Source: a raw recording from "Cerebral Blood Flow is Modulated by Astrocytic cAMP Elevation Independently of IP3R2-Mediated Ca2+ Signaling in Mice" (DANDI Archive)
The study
The authors ask whether raising cAMP in astrocytes, which wrap brain vessels, changes vessel diameter, and whether that needs calcium release through IP3R2. bPAC, a bacterial enzyme that makes cAMP under blue light, was expressed in mouse cortical astrocytes; other mice are controls.

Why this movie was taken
It is one of many recordings, from the control group compared with bPAC mice; it was not chosen for what it shows. Awake male, 12 weeks; the metadata name an Itpr2 (IP3R2) mutant line, so the exact genotype is unsure. Surface view of somatosensory cortex, one-photon macroscope. Albumin-mScarlet labels plasma, so vessels are bright; vessel types are not labelled. Left: fluorescence. Right: smoothed change from the first 14 s, -5% (black) to +5% (white), mid-grey none. Bright lines along both walls mean widening, dark lines narrowing; one of each means movement. Clip 0 to 89.4 s, 150 frames 0.6 s apart, each averaging three raw frames, from part of a longer recording. Blue light 14.2 to 15.2 s; dimming of all vessels during it is light leak. Small sideways shifts were corrected and broad brightness changes divided out; slow, even vessel brightening can come from background bleaching. Scale not recorded.

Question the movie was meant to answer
Does the diameter of surface vessels change, or not, around a blue-light pulse in a control mouse, and if so where and when?

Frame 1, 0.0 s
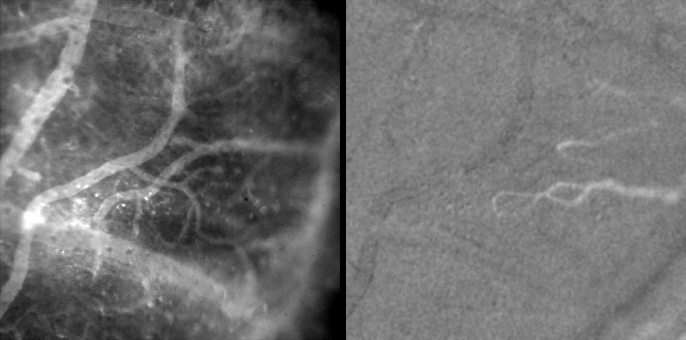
The cortical surface is supplied by pial arteries and arterioles, whose smooth muscle sets their diameter, and drained by thinner-walled, more passive veins. Astrocyte endfeet line the brain side of this network and wrap vessels that dive into the cortex; other work suggests that they help set vascular tone. Circulating albumin-mScarlet fills the lumens here, revealing broad trunks, finer looping branches and a hazy bed of small vessels. The upcoming blue pulse would raise astrocytic cAMP if bPAC were present. This control mouse instead tests what light, arousal and spontaneous vasomotion do without that enzyme; the uncertain Itpr2 genotype limits inference about IP3R2.

Before light, the fine vessels are already not uniformly at their baseline. A thin, branching, rejoining path, whose stem leads to the right-hand trunk, and a hairpin branch above it are brighter than their 14 s average. Each brightens as a single line along the lumen, so a red-cell-poor stretch of blood is a reasonable guess: red cells exclude albumin-mScarlet, and more plasma means more signal. A wider small lumen, whose two wall signals would merge into one line, or a focus change could look similar. The prominent trunks show only faint darkening, mostly along their full width, as expected from background bleaching, with no convincing paired wall lines.

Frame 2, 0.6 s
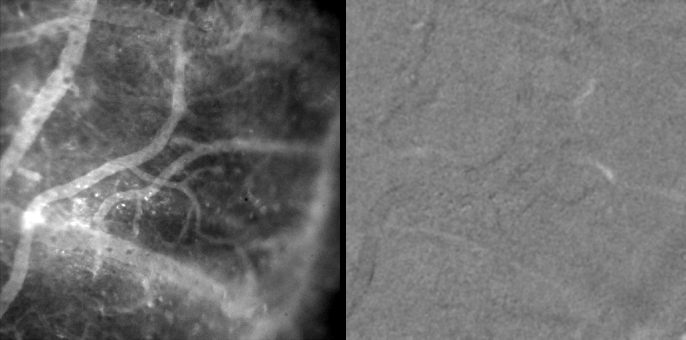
Plasma content is shifting quickly within a few fine vessels, while the large surface vessels hold their calibre. The whole branching, rejoining path and the bend of the hairpin above it have returned almost to baseline within 0.6 s. The hairpin's lower limb, which leads into the same stem, is now bright instead, so the bright stretch seems to have moved along the vessel toward the stem and the right-hand trunk. A second short bright segment appears in a separate vessel.

Smooth muscle usually takes longer to change tone and would not be expected to pass a short bright segment along a lumen. A moving red-cell-poor stretch of plasma would, without any wall movement, and flow from fine branches toward a larger vessel would make these venules. Two frames cannot prove transit, and a brief focus shift remains possible, especially since the darkening of the trunk at the right-hand margin of the window also faded, too fast for bleaching alone.

No vessel shows convincing paired wall lines, so this pre-light interval gives no evidence of dilation or constriction.

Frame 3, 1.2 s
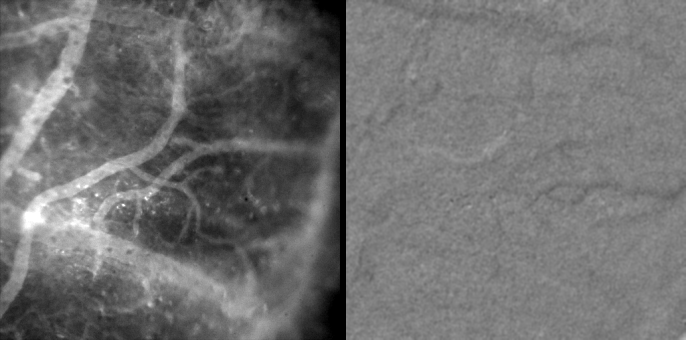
Plasma content is still fluctuating in the fine vessels, and the changes look more like transit along a lumen than a change of tone. One thin vessel that was faintly brighter at 0.6 s now carries its bright stretch further along, curving to meet or cross the central trunk. That apparent advance is what a passing red-cell-poor stretch would give, though two frames cannot exclude separate flickers.

The branching, rejoining path has meanwhile become slightly darker than baseline, the bright stretch in the adjoining hairpin limb has gone, and the broad vessel along the top of the window has darkened faintly. Red-cell-rich blood following the plasma could do this by excluding albumin-mScarlet. Narrowing is less likely: the path went from bright to dark in 1.2 s, and its lines are mostly single. A brief focus shift remains possible.

The large trunks show no convincing paired wall lines, so their calibre appears steady before the light.

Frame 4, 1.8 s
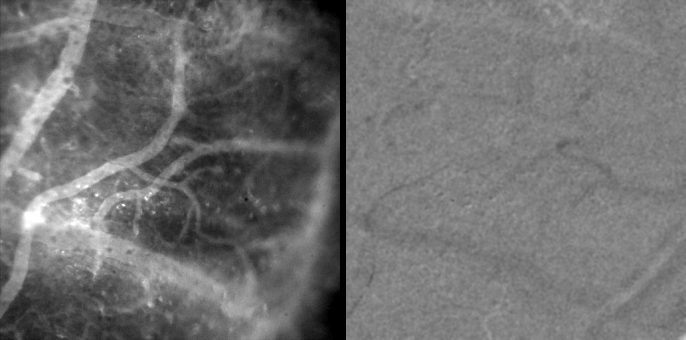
The fine vessels are still fluctuating from frame to frame without a lasting change in calibre. The loop of the branching path has largely lost its darkening, while the hairpin that joins the same stem has darkened. The vessel along the top has gone from darker to brighter than baseline. Reversals within 0.6 s are too quick for smooth muscle tone and fit changing red-cell content, though a slight focus change could also do this. The bright stretch I read as advancing toward the central trunk has vanished rather than reappearing further along, so that transit reading is weaker, although it may have passed on between frames.

The right-hand trunk carries a faint bright band beside a darker outer one. Nearby tissue has not shifted measurably, so streams of blood with different red-cell content flowing side by side are a likelier explanation than displacement of the brain. Faint dark lines along single walls of the central and lower trunks are also hard to blame on movement, but the trunk's width is only about 1% below its average, within its normal scatter, and does not show narrowing.

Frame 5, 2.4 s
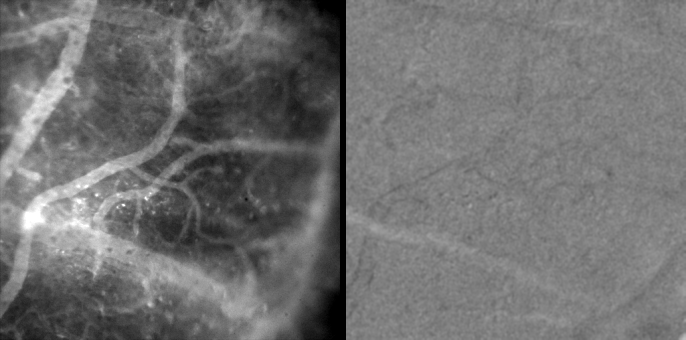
The broad lower vessel's plasma signal has risen within 0.6 s, and probably its contents rather than its calibre changed. A wide, continuous bright band now runs along the vessel, which was slightly darker than baseline at 1.8 s. It lies within the lumen instead of splitting into two wall lines, so it is not evidence of dilation. A red-cell-poor stream is a reasonable guess, because blood entering veins from different tributaries can flow side by side with little mixing, though this vessel's type is unknown. A small focus change remains possible.

The vessel below the bright junction has kept its dark line on one wall and gained a fainter one on the other. This is the first hint of paired narrowing, but it amounts to only about 2% of the vessel's width and needs to persist. The central trunk still darkens mainly along one wall, with its width about 1% below average and the neighbouring tissue still in place, so it shows neither clear narrowing nor clear movement. The right-hand trunk's bands have weakened, as has the dark hairpin, so both were transient.

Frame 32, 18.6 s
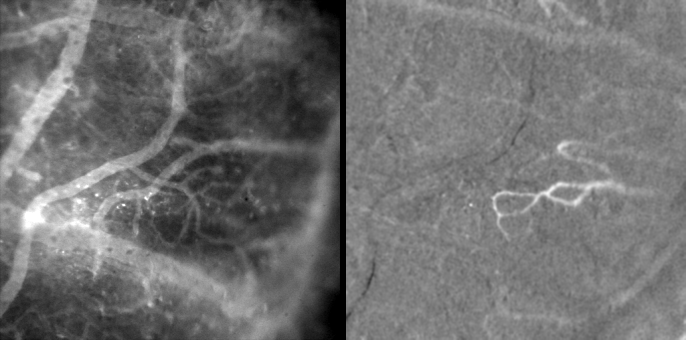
The central trunk has dilated around the light pulse and returned to baseline, so it is very probably an artery. At 14.4 s, just after light-on, most of it was still at its resting width; by 15.0 s both walls had moved outward, and at 15.6 s the trunk was about 13-20% wider. It was within about 4% of rest by 17.4 s and back by 18.6 s. Its continuation below the bright junction and a tree of side branches took part, while the equally prominent left-hand trunk stayed within about 3% and the broad lower vessel showed only a dark band within its lumen. Nearby tissue shifted by less than 2% of the trunk's width, so neither movement nor defocus can account for it. Relaxing smooth muscle, then regaining tone, can.

This needs no bPAC. Blue light by itself can relax arteriolar smooth muscle in anaesthetised mice without opsins [PMC5290324], and locomotion rapidly dilates pial arteries in awake mice [PMC7556878]. Both fit here, because the brain also moved slightly during the response. The trunk can dilate without light: it and its branches widened by about 5-9% at 8.4 s, also with slight movement. The light response is larger and starts within the pulse.

The fine looping path, near baseline at 17.4 s, has brightened again along single lines. Such filling also occurred at 9.0 and 11.4 s, reaching the right-hand trunk about 0.6 s later at 9.6 s, which fits red-cell-poor plasma in venules.

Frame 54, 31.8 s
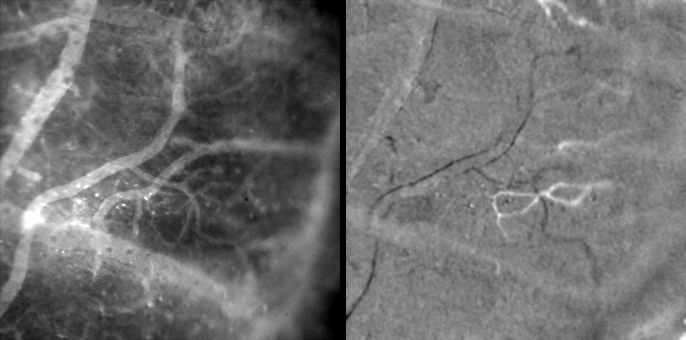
The central artery has widened spontaneously and has now constricted below its resting width together with its branches. Its diameter rose by about 4-7% at 28.8 s, just after slight brain movement at 27.6 s, and the upper trunk stayed wide until 30.6 s. By 31.8 s the trunk was about 3-6% narrower than at rest, with dark lines on both walls near its bend and mainly on one farther along. The lower continuation and the side-branch tree darken too, which fits smooth muscle contracting across connected arterioles. The walls move unequally, but the neighbouring tissue shifts too little to make this mere displacement. Coming more than 13 s after light-off and alongside movement, the sequence looks like arousal-linked or spontaneous vasomotion rather than a response to the pulse.

The looping venules have kept filling with paler, probably red-cell-poor blood, at about 21.0, 22.8, 25.2 and 27.6 s as well as now. They did so while the artery was at rest, widening or narrow, so their filling does not simply follow arterial tone.

The broad lower vessel only brightens evenly, as background bleaching could produce, without paired walls.

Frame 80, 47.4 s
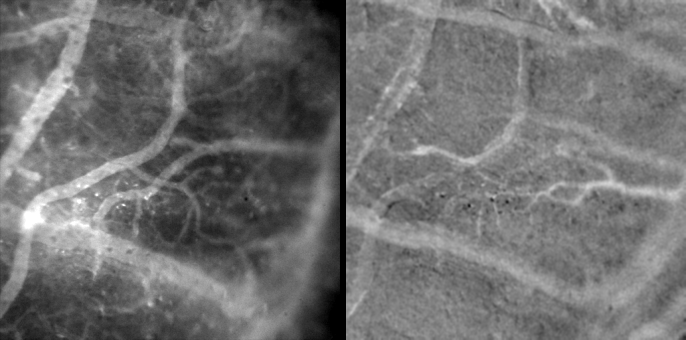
The central artery has passed through another brief dilation. It recovered from its narrowing, widened by about 3-11% along its length at 35.4 s, with its side branches bright as well, and was back near rest by about 37 s. The brain moved slightly at 34.8 s, so a fidget or arousal is the likeliest trigger. A weaker widening of the upper trunk, about 5% at 46.8 s, is now fading about 32 s after light-off.

A stretch of red-cell-poor plasma is probably passing through the fine looping network toward the right-hand trunk. Its brightening filled the loops at 46.8 s; by 47.4 s it had faded from their far end and entered the larger vessel they join. Flow from fine branches into a larger vessel is the venous pattern, so these are probably venules.

A pale stream has also built up since about 36 s. It comes along a thin side vessel, lies over part of the central trunk as far as the bend, and continues into a long branch toward the right-hand trunk. Neither of these connecting vessels showed wall lines when the artery dilated, so a small vein crossing the artery is a better guess than a stream inside it.

The broad vessels have brightened evenly, as background bleaching could produce, and the left-hand trunk's width has stayed within about 2%.

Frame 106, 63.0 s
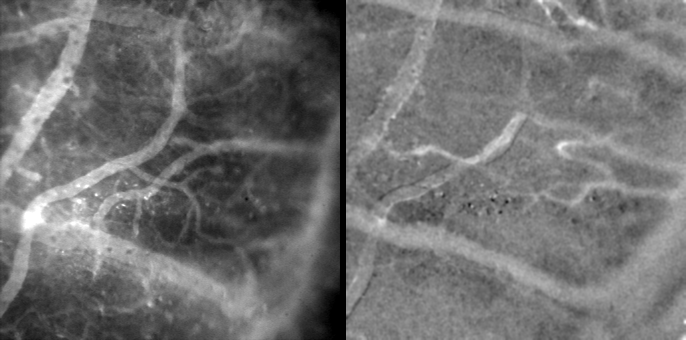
Red-cell-poor plasma is probably refilling the fine looping venules, as it has several times in this interval (about 51.0, 53.4, 55.8 and 57.6 s). Their vessels were near baseline at 61.8 s, brightened first in the finer branches at 62.4 s, and by 63.0 s were bright up to the right-hand trunk and through the neighbouring hairpin. This order supports drainage toward the trunk. A separate fine vessel near the top brightened at the same time, but it stayed bright through many earlier fillings and gaps of the loops, so coincidence is likelier than a shared cause.

The artery has been quiet: its width has stayed within about 4% of rest since 48 s, with no widening like the earlier ones. The pale band over it, between the bend and the side vessel, has strengthened and remains continuous with the long branch beyond the bend. That again suits a small vein crossing the artery, with slow background bleaching adding to its contrast. The dark lines that switch walls along the trunk do not amount to narrowing.

The left-hand trunk was about 3% wider for a few seconds around 56-59 s and is now about 1-2% above rest, too small a change to separate from its brightening. No clear dilation or constriction is evident about 48 s after light-off.

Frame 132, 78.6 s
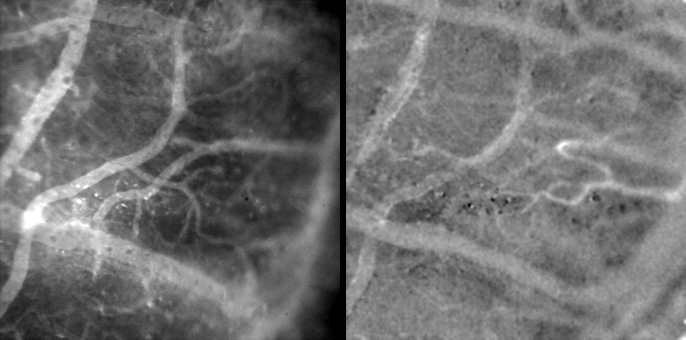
The central artery has dilated twice more, well after the light. It was about 6-9% wider at 67.2 s and stayed wide until 69.0 s, with lines along its walls and its side branches bright; it then dropped to about 2-6% below rest between 71 and 74 s. A second, shorter widening of about 3-8% peaked at 75.6-76.2 s. Slight brain movement accompanied both, at 67.2 and 75.0 s, so arousal or small body movements are the likeliest cause, and the undershoot suggests smooth muscle regaining tone.

Plasma-rich, red-cell-poor blood is probably still draining in bursts through the fine looping venules. They were quiet from 63.6 to about 70 s, spanning the first dilation, then filled at 70.8, 73.2, 75.6 and 78.0 s. In the last burst the finer branches and loop brightened by 78.0 s, and by 78.6 s the signal extended strongly to the right-hand trunk, with the hairpin now filled too. This repeats the earlier branch-to-trunk order. The quiet spell could reflect faster or better-mixed flow while the artery was wide, but earlier fillings did not follow arterial width closely, so this is a guess.

The pale path crossing the artery faded during the undershoot and has partly returned. About 63 s after light-off, no sustained calibre change is evident.

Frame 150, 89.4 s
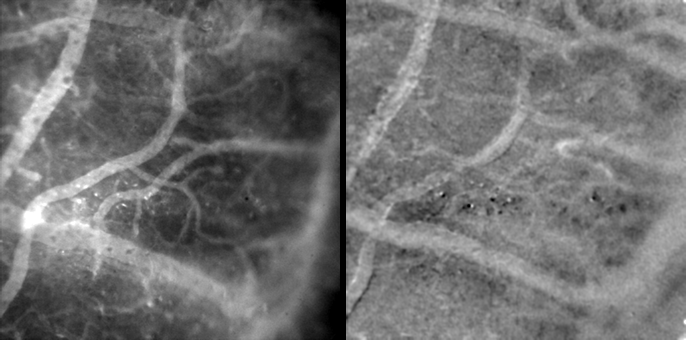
The fine looping venules have lost their plasma-rich filling, while the neighbouring hairpin behaves separately. The loops have stayed near baseline since about 81 s, yet the hairpin stays bright, weaker at 88.2 s and partly recovered by 89.4 s, without its signal clearly advancing into the stem. The hairpin is therefore less likely to belong to the same drainage burst. Slow or stalled red-cell-poor plasma is a reasonable guess, and a local focus change remains possible.

The central artery has widened once more, by about 3-5% from 86.4 to 88.2 s, and is back within about 2% of rest. This is small beside the widening around the pulse and comes more than 70 s after it, so it looks like continuing spontaneous vasomotion. Dark lines along single walls at the bend and on the lower continuation do not show narrowing.

Across the clip, the artery's largest change is its dilation around the light: it began within the pulse, peaked at about 13-20% at 15.6 s and was gone by 18.6 s. Smaller dilations came before it, at 8.4 s, and after it, near 29, 35, 67, 76 and 86 s, mostly with slight brain movement. A brief light-linked response, direct or through arousal, is therefore likely even without bPAC. No sustained dilation or constriction followed.

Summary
Surface arteries set blood supply through smooth muscle tone, and thinner-walled veins drain the cortex. In this control mouse the central trunk behaved as an artery. Together with its lower continuation and side branches it dilated around the light pulse, both walls moving outward, while the other large vessels changed by about 3% or less or only in brightness. It also dilated at 8.4 s, before light, and near 29, 35, 67, 76 and 86 s, by about 3-11%, and narrowed by up to 6% at 31.8 s and 71-74 s. Slight brain movement accompanied most of these dilations, and the window's margin was disturbed at several of them, so many were probably arousal- or movement-linked. The tissue beside the trunk shifted by only about 2% of its width or less, too little to imitate the larger ones.

Fine looping vessels, probably venules, filled with brighter, probably red-cell-poor blood about twenty times before 79 s. The signal reached the right-hand trunk about 0.6 s after the far branches. Later, broad vessels brightened evenly across their lumens, which background bleaching could explain.

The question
Yes, briefly. The central artery was at rest just before the light, began widening between 14.4 and 15.0 s, within the 14.2-15.2 s pulse, reached about 13-20% at 15.6 s, and was back by 18.6 s. Two other control recordings, one from this mouse, show arterial wall lines at the same time, so chance vasomotion is unlikely. Without bPAC it cannot come from bPAC-made cAMP. Light alone dilates surface arterioles, not veins, in anaesthetised mice without opsins [PMC5290324], and pial arteries dilate fast and strongly with locomotion in awake mice [PMC4181491]. This movie cannot separate a direct light effect from a startle. No sustained dilation or constriction followed. One bPAC recording showed a similar early widening and then a second, longer-lasting one that is absent here, so a lasting late response is a better sign of bPAC action than the early one.

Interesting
1. The looping venules fill intermittently. Uneven red-cell entry at upstream branches could send plasma-rich bursts through them. I am fairly sure of the branch-to-trunk direction and moderately sure of the cause; filling did not closely follow arterial width. Labelled red cells imaged with plasma at high speed should show opposite signals.

2. A pale stream lies over part of the central artery and is continuous with a thin side vessel and with a long branch beyond the bend (clear at 47.4 and 63.0 s). Neither showed wall lines when the artery dilated, so a small vein crossing the artery is my best guess. Imaging in depth, or a smooth muscle label, would settle it.

3. Bright puncta between the trunk and lower vessel gradually became dark-bright pairs from about 15 s on, strengthening to 89.4 s. They could be perivascular macrophages that took up albumin. The pairs are probably residual drift or slow brightness change: a shift of about a tenth of a pixel could suffice. Macrophage labelling would test their identity.

